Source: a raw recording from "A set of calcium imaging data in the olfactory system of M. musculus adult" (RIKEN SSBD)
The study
In vivo two-photon calcium imaging at several levels of the adult mouse olfactory system, comparing activity during nasal airflow and during odors at several dilutions.

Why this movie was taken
It is one trial of a concentration series that also includes blank, butyric acid and other 'Hex' trials. The mouse is tracheotomized, with artificial sniffing (one cycle per 0.6 s, inferred). The odor is 'Hex' (hexanoic acid or hexanal) at 1:8100, read from the file label. GCaMP3 (brighter when calcium rises) is in mitral/tufted cells of the olfactory bulb, probably their dendrites in glomeruli (inferred). Both panels show the same 509 x 24 µm strip, 0.66 µm per pixel. Top: fluorescence in gray. Bottom: dF/F against the mean of 48-53 s; black no change, red +30%, yellow +80%, white +150% or more, blue -25%, cyan -50%. Each frame averages 3 scans, 0.106 s apart, covering 48.0-69.8 s of a 73 s recording. Stimulus times are not recorded; odor onset at about 55 s is inferred from other trials. No motion or bleaching correction; detector offset is not subtracted. The recording was not selected for its content and may be uneventful.

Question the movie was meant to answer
Does mitral/tufted cell calcium change around the time of this odor dilution, and if so where, when and in which direction?

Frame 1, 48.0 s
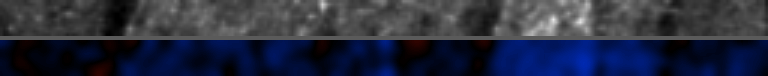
The mitral and tufted cells of the olfactory bulb carry odor information from nose to cortex, and this strip probably cuts through their apical tufts in a row of glomeruli. Sensory neurons sharing one receptor type converge on each glomerulus and release glutamate onto the tufts, while periglomerular and granule cells inhibit the mitral/tufted cells, so an odor can raise or lower their calcium. GCaMP3 reports that calcium. Each artificial sniff can also drive these cells without odor, because some sensory neurons respond to airflow itself. The trial asks whether a weak Hex stimulus (1:8100) adds anything to that airflow-driven activity.

The cells are now in the pre-odor period, if onset is near 55 s. The brightest stretch of neuropil, plausibly one glomerulus, is bounded on one side by a dark gap that may be a vessel or interglomerular space. Its calcium signal sits moderately below its own baseline mean, more clearly than in most of the strip, where the dip is slight and patchy. Since that mean spans several sniffs, the tufts may be between airflow-driven calcium rises, with this glomerulus perhaps more strongly sniff-coupled. One frame cannot separate that from slow drift or noise; a return every 0.6 s would support it.

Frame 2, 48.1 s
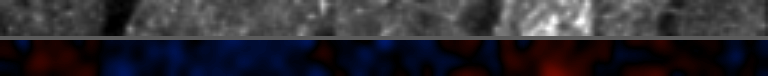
The tufts in the brightest glomerulus have probably just been driven by a sniff: within about 0.1 s their GCaMP3 signal climbs from clearly below its baseline mean to slightly above it. If this is an airflow response, sensory axons are releasing glutamate together onto these tufts, and calcium enters through NMDA receptors and voltage-gated channels as the dendrites depolarize.

The rise is strongest in this glomerulus, while the long stretch of neuropil beyond the dark gap stays slightly below its mean, so a uniform brightness change does not explain it. That fits the earlier guess of stronger sniff coupling here, but one step is not a rhythm. A small focal shift with pulse or breathing could also brighten this patch. With odor onset inferred near 55 s, this is not an odor response.

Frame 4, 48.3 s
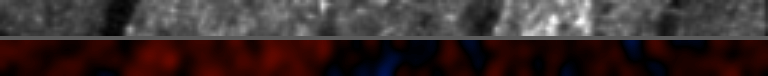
The mitral/tufted tufts in different glomeruli do not rise together. In the brightest glomerulus and the dimmer neuropil adjoining it, GCaMP3 fluorescence peaks at about 48.2 s, roughly 10% and 7% above the mean, and is almost back at the mean by 48.3 s. The long neuropil stretch across the strip, slightly below its mean at 48.1 s, climbs more gradually and is highest now, while the neuropil between the two stays near its mean.

If both rises are airflow-driven, the two territories probably follow the sniff at different phases. In other bulb recordings, mitral and tufted cells do fire at different sniff phases, set by the timing of sensory input and by local inhibition.

The fall in the bright glomerulus is quick but within reach of calcium clearance. GCaMP3 fluorescence halves in about 0.2 s after a short spike train in cortical slices [PMC3465963], and a signal relaxing toward a floor well below its mean would drop about this fast. The tufts hold their place sideways, so only movement in depth remains as a rival. A repeat of this order about 0.6 s later would support sniff coupling.

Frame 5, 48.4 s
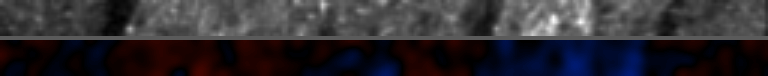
The tufts in the brightest glomerulus are losing calcium again: their GCaMP3 signal is now about 5% below its baseline mean, 0.4 s after the first low point at 48.0 s. The long neuropil stretch across the strip is only easing down and stays slightly above its mean, so the two territories still differ in timing.

The dimmer neuropil adjoining the bright glomerulus dips with it by the same amount, while the dark gap on the other side stays at its mean. The two tuft territories therefore seem to share one drive, as two parts of a single glomerulus or two neighbours with the same sniff phase. Waning sensory glutamate, perhaps helped by periglomerular inhibition, would let their calcium fall like this.

A tracheotomized mouse breathes independently of the artificial sniff, and in anesthetized mice breathing often runs at 2-3 per second, which could also move the bulb. A full cycle near 0.4 s would point to breathing, and near 0.6 s to the sniff.

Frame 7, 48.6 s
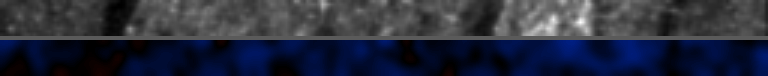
Calcium in the mitral/tufted tufts is passing the low point between airflow responses, with the territories still offset in time. In the brightest glomerulus and the dimmer neuropil beside it, the GCaMP3 signal falls to a low of about -13% and -10% at 48.5 s, then begins to recover. The long neuropil stretch crosses its mean at 48.5 s and is about 5% below it now, as most of the strip is to a lesser degree.

This state resembles that at 48.0 s, about one artificial sniff earlier, which modestly favors a 0.6 s rhythm over 0.4 s breathing. The bright glomerulus took about 0.3 s to go from peak to low, a pace that fits calcium clearance as sensory glutamate input wanes, perhaps with periglomerular inhibition.

The small strip-wide dip could also include a shared focus or brightness change. A new rise in the bright glomerulus near 48.8 s, followed by the long stretch, would strengthen the sniff reading.

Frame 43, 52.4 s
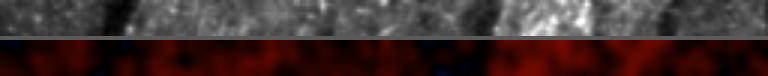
The mitral/tufted tufts are cycling around an unchanged resting level, almost certainly following the artificial sniff. Since 48.6 s the brightest glomerulus has peaked once every 0.60 s, swinging about 12% either side of its mean; the latest cycle is high at 51.8 s, lowest at 52.1 s and high again by 52.3 s. The long neuropil stretch across the dark gap swings only about 5% and lags by roughly 0.1 s: it peaks at 51.9 s, and is clearly up again only now.

This is the repeat I asked for, in the same order as near 48.2 s, and it rules out a 0.4 s breathing rhythm. The dimmer neuropil beside the bright glomerulus shares its phase, while the dark gap hardly changes, so these tufts probably receive an early airflow-driven input together. The tissue shifts sideways by less than 0.1 µm, so pressure could matter only by moving it in depth.

Neither territory shows a sustained change before the inferred odor onset, so Hex would have to alter this cycle's size, timing or mean level.

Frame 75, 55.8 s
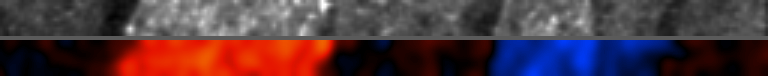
The mitral/tufted tufts have shifted from the airflow rhythm to opposing responses, probably to Hex reaching the nose. Most of the long stretch I treated as one territory now behaves as a single glomerulus: its GCaMP3 signal leaves a slight dip at 55.2 s, reaches about +47% at 55.5 s and eases only to about +30% before the next sniff. This far exceeds its earlier 5% swings and stops sharply at the near-baseline neuropil beside it, as expected if sensory axons carrying a Hex-sensitive receptor drive these tufts with glutamate.

The previously brightest glomerulus and adjoining dim neuropil miss the sniff rise due at about 55.3-55.4 s, so their suppression begins in the same sniff as the excitation. They sink to about -20% and -14% at 55.7 s. Lateral inhibition through periglomerular, short-axon or granule cells could do this, as could weaker sensory input; in other bulbs, suppressed mitral/tufted calcium often goes with reduced glutamate in the same glomerulus [PMC8059884].

Opposite changes with little shift of the tissue argue against movement. The blank trial of this strip shows no excitation, but both territories dip by 5-9% from about 55.3 s. A valve or airflow change may therefore explain part of the suppression, though not the excitation.

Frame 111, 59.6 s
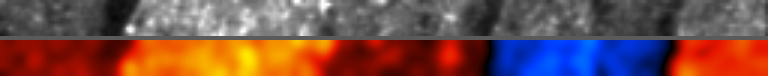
The mitral/tufted tufts are now in a sustained, spreading response, probably to Hex still arriving with each sniff. The first excited glomerulus, strongest at about +65% near 56.7 s, now cycles between about +30% and +60%, so its tufts, though still sniff-driven, do not return to baseline between sniffs. Input keeps renewing calcium, and slow GCaMP3 decay smooths it.

A second glomerulus, past the suppressed pair at the far end, joined at about 56.0 s, one sniff after the first, and now swings between roughly +15% and +40%. Early inhibition may have held it back. Low sensitivity is a weaker explanation, because its strong rise also waits for the second sniff at Hex 1:2700 and 1:100. It peaks slightly before the first. The flanking neuropil also rises by about 5-15%, through weak drive or scattered light, and a hotter spot within it, perhaps a single dendrite or cell, has built up to over +25%.

The brighter member of the suppressed pair has sunk to about -23 to -29%, the dimmer to -15 to -21%. Their sniff swing has shrunk about fourfold, yet still leads the first glomerulus by about 0.15 s. In the blank trial that swing largely persists, so Hex reduces or opposes the airflow drive here. The pair was already low before its immediate neighbour, the second glomerulus, became active, so inhibition from that neighbour cannot have started the suppression.

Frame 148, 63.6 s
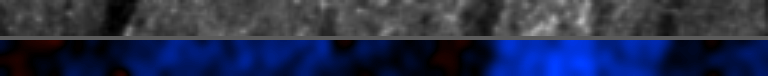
The mitral/tufted tufts have left the excited state, probably because Hex has stopped arriving. The first excited glomerulus fell from about +48% at 61.5 s to its mean by 62.1 s, a pace that calcium clearance explains, and has since stayed about 10% below its mean with only a weak sniff swing. The second glomerulus outlasted it. At 62.0-62.1 s, as the first collapsed, the second returned to about +40%, the hotter spot reached +38% and the flanking neuropil about +20%, before all faded toward baseline by about 63 s. Release from inhibition by the first glomerulus could produce this brief burst, as could an airflow change when the odor valve closed.

Clearance does not explain the undershoot. Adapted sensory neurons, presynaptic inhibition of their axons or lingering inhibition of the tufts could all reduce airflow drive there. Because the flanking neuropil still cycles near its mean, uniform bleaching is an unlikely cause.

The suppressed pair is recovering its sniff response: the brighter member's signal peaks at about -17% at 62.0 s, -10% at 62.6 s and -6% at 63.2 s, then falls back to about -21% by now. Its suppression outlasts the first glomerulus's excitation by more than a second but eases as the second fades. Continuing lateral inhibition from the second glomerulus is therefore possible, alongside slow inhibition or reduced sensory input.

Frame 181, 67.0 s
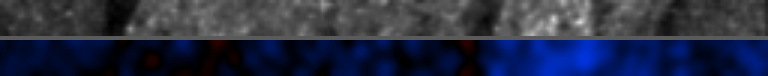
The mitral/tufted tufts have largely returned to the airflow-driven rhythm, so the after-effects of the probable Hex response were reversible. The suppressed pair recovered first: by about 64.4 s each sniff again lifted its GCaMP3 signal to its mean, and it has cycled steadily since. In the latest cycle the brighter member climbs from about -18% at 66.5 s to slightly above its mean at 66.7-66.8 s, then falls back toward -15% by now. Sniff-driven calcium entry is therefore close to its former strength.

The first excited glomerulus has lost its steady undershoot more slowly, over about two seconds. It now peaks only about 3% above its mean at 66.8-66.9 s, again about 0.1 s after the pair. The return of both swing and order fits sensory neurons recovering from adaptation, or presynaptic or tuft inhibition fading; calcium alone cannot tell these apart.

Recovery is not quite complete. The brighter member of the pair averages about 5-8% low, and the second excited glomerulus about 5% low with a smaller swing than before. In the blank trial these territories sit only about 2% and 1% low at this time, so slow drift accounts for part of the deficit, with residual inhibition a possible remainder.

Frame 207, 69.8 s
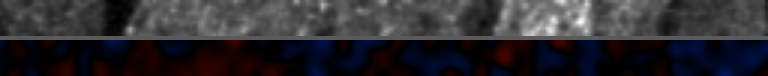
The mitral/tufted tufts have settled back into the airflow-driven cycle, so the difference from 67.0 s is mostly sniff phase, not further recovery. In the brighter member of the suppressed pair, GCaMP3 fluorescence falls from near its mean at 69.2 s to about -20% at 69.5 s, then returns by 69.7-69.8 s. The slower fall and quicker return fit gradual calcium clearance followed by a synchronized burst of sensory glutamate. The first excited glomerulus again lags by about 0.1 s, reaching its low at 69.6 s and rising slightly above its mean only now, so the original order persists.

This member of the pair still only just reaches its mean at each peak and averages about 9% below it, while the second excited glomerulus averages about 5% low with a reduced swing. The blank trial ends with the pair about 4% low and the second glomerulus unchanged, so drift explains some of this and lingering inhibition could explain the rest.

Over the trial, two glomeruli were excited and the pair between them suppressed, largely reversibly, from about 55 s. Hex is the probable cause: the blank shows no such excitation and only a shallow dip, and the trial at Hex 1:2700 repeats the pattern.

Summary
In the olfactory bulb, sensory axons release glutamate onto mitral/tufted tufts, probably within the glomeruli seen here, while local interneurons inhibit them. GCaMP3 follows the resulting calcium. From 48 to 55 s the tufts cycle around a stable mean once every 0.60 s, the artificial sniff. The brightest glomerulus (swing about 12%) and its dim neighbour lead the long neuropil stretch (about 5%) by about 0.1 s.

At about 55.3 s most of that stretch jumps up as one glomerulus. It is strongest near 56.7 s, at about +65%, then declines slowly while still cycling with each sniff. A second glomerulus at the far end joins one sniff later, at about 56.0 s, and swings between about +15% and +40%. The pair between them loses its sniff rise from 55.3 s; its brighter member settles at about -25% and its dimmer at about -17%.

Excitation in the first glomerulus collapses between 61.5 and 62.1 s and gives way to an undershoot of about 10%. As it collapses, the second glomerulus and flanking neuropil rise briefly, then fade by about 63 s. The pair again reaches its mean at each sniff by about 64.4 s. At 69.8 s the airflow rhythm and its order are back, with small deficits.

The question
Yes: calcium changes in both directions, and the movie shows where and when clearly. Two glomeruli rise, one from about 55.3 to 62 s and the other from about 56.0 to 63 s. The pair between them falls from 55.3 s and recovers most of the way by about 64 s. Opposite changes in neighbouring territories, with sideways shifts below 0.3 µm, argue against movement or bleaching. Percentages are probably underestimates, because the detector offset is not subtracted.

Attribution to Hex is well supported but not complete. The blank trial shows no excitation like this. It does show a 5-9% dip in the brighter member of the pair and the first glomerulus from about 55.3 s, lasting several seconds, with sniff swings largely kept, so a valve or airflow change probably contributes to the suppression. Hex 1:2700 gives the same pattern, and 1:100 excites the first glomerulus more. Stimulus times are not recorded, and each dilution examined here is a single trial.

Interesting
1. The pair's suppression starts in the same sniff as the first glomerulus's excitation, about 100 µm away, and before its immediate neighbour is active. Lateral inhibition at a distance, or less sensory input, could cause it; in other bulbs suppressed mitral/tufted calcium often goes with reduced glutamate [PMC8059884]. I am confident of the timing, unsure of the mechanism. Imaging glutamate release in the same glomeruli would separate these.

2. The second glomerulus's strong rise comes one sniff after the first's. The delay stays at about one sniff at Hex 1:2700 and 1:100, so low sensitivity is an unlikely explanation, and early inhibition or slowly building excitation is more plausible. Local GABA block and imaging of its sensory axons would test this. Its brief rise as the first glomerulus collapses might likewise reflect release from inhibition.

3. The pair leads the first excited glomerulus by about 0.09 s before and after the odor, and by about 0.15 s during it. Glomeruli may have characteristic sniff phases set by airflow-sensitive input, which odor can shift. My confidence in the lead is high and in the size of the shift moderate, since it is under one frame. Faster imaging with a calcium-independent reference dye, while varying sniff rate, would test it.

